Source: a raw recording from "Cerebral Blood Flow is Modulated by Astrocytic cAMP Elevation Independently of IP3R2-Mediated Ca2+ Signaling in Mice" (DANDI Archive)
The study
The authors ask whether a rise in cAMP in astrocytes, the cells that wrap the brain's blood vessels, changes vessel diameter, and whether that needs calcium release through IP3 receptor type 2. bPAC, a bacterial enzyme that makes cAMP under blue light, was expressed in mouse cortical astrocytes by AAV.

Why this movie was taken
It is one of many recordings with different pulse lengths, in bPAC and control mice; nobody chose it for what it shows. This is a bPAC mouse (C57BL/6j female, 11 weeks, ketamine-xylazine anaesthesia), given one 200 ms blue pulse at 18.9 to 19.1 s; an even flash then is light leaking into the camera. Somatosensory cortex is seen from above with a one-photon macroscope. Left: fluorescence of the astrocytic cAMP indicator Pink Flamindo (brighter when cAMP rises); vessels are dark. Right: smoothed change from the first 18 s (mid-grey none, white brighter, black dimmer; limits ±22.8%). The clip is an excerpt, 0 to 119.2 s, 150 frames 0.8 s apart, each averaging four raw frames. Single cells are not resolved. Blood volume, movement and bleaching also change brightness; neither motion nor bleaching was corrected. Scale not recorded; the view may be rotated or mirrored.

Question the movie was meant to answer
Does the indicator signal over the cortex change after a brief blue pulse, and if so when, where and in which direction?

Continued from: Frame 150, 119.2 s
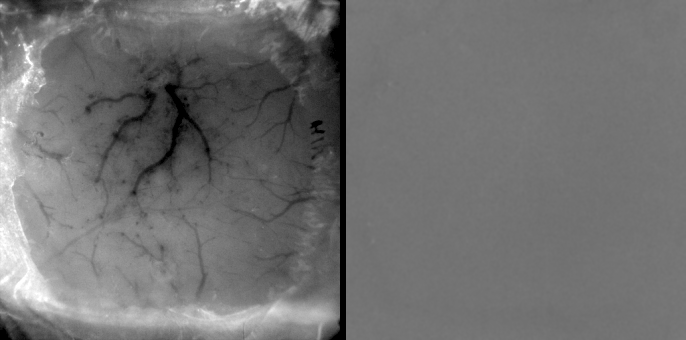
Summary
Astrocytes balance cAMP synthesis against breakdown by phosphodiesterases. Here they also carry bPAC, which should make cAMP directly when lit. From 0 to 18.4 s Pink Flamindo stayed at baseline apart from a slow drift of about 0.02% per second. At 19.2 s the frame mixes 2 to 4% of leaked blue light with an early response. The indicator then kept brightening over the exposed cortex after the light ended, peaking everywhere at about 24.8 s, at about 21% far from the venous trunk and 9 to 14% around it. This fits bPAC making cAMP in the dark faster than phosphodiesterases remove it. As bPAC probably relaxed, clearance took over: at 40 to 41.6 s the cortex around the trunk kept 3 to 6% and the far cortex 13 to 15%; by 53.6 s little but a few foci remained, and the last trace was lost at about 65 to 70 s. No front crossed the cortex and no second rise followed through 119.2 s. The remaining darkening, about 2% by the end and shared with the margins, continues the drift seen before the pulse, so it is probably bleaching or dimmer illumination. Large vessels showed no visible width change.

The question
Yes: the indicator signal rises after the pulse. The frames at 20.0 to 21.6 s show brightening that outlasts the light across the exposed cortex, strongest far from the venous trunk. It peaks nearly 6 s after the pulse, falls through 34.4 to 53.6 s and is essentially gone by about 65 s, with no drop below the expected drift. The movie answers timing, place and direction clearly, except for the first second, which is mixed with leaked light. Two control mice given longer pulses (1 and 3 s) show the leak but no rise that outlasts it, and two other bPAC mice given the same pulse show a similar rise and fall. A direct light effect on the indicator is therefore unlikely, and cAMP made by bPAC is the probable cause. Blood volume changes could still shape the decay.

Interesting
1. The far cortex held its signal longer than the trunk region, reaching half its peak at about 43 to 45 s instead of 38 to 39 s, and its fall sped up until about 41 s. The indicator may be near its ceiling there: in another recording of this mouse a 1 s pulse raised the far peak by only a tenth, but delayed its half-decay by about 20 s. More bPAC drive or slower clearance could also contribute. I am confident of the difference, moderately of the ceiling. A series of shorter pulses, mapped bPAC expression and phosphodiesterase inhibition could separate these.

2. Small foci far from the trunk were present within seconds of the pulse, kept their height above their neighbours until about 52 s, and faded in place by about 65 to 70 s without visible spread. They may be clusters of strongly transduced astrocytes whose cAMP stays largely local despite gap junctions. I am confident they are fixed, much less of their origin. Two-photon imaging, with and without gap-junction block, followed by histology could test this.

3. A patch around fine vessels in the far cortex gained about a tenth less than its surroundings from 20.0 s onward and faded in proportion. That makes a late local dilation unlikely; weaker bPAC drive, less responsive indicator or more background light could cause it, and I have low confidence in any one. Mapped expression and repeated pulses with haemoglobin imaging would help.

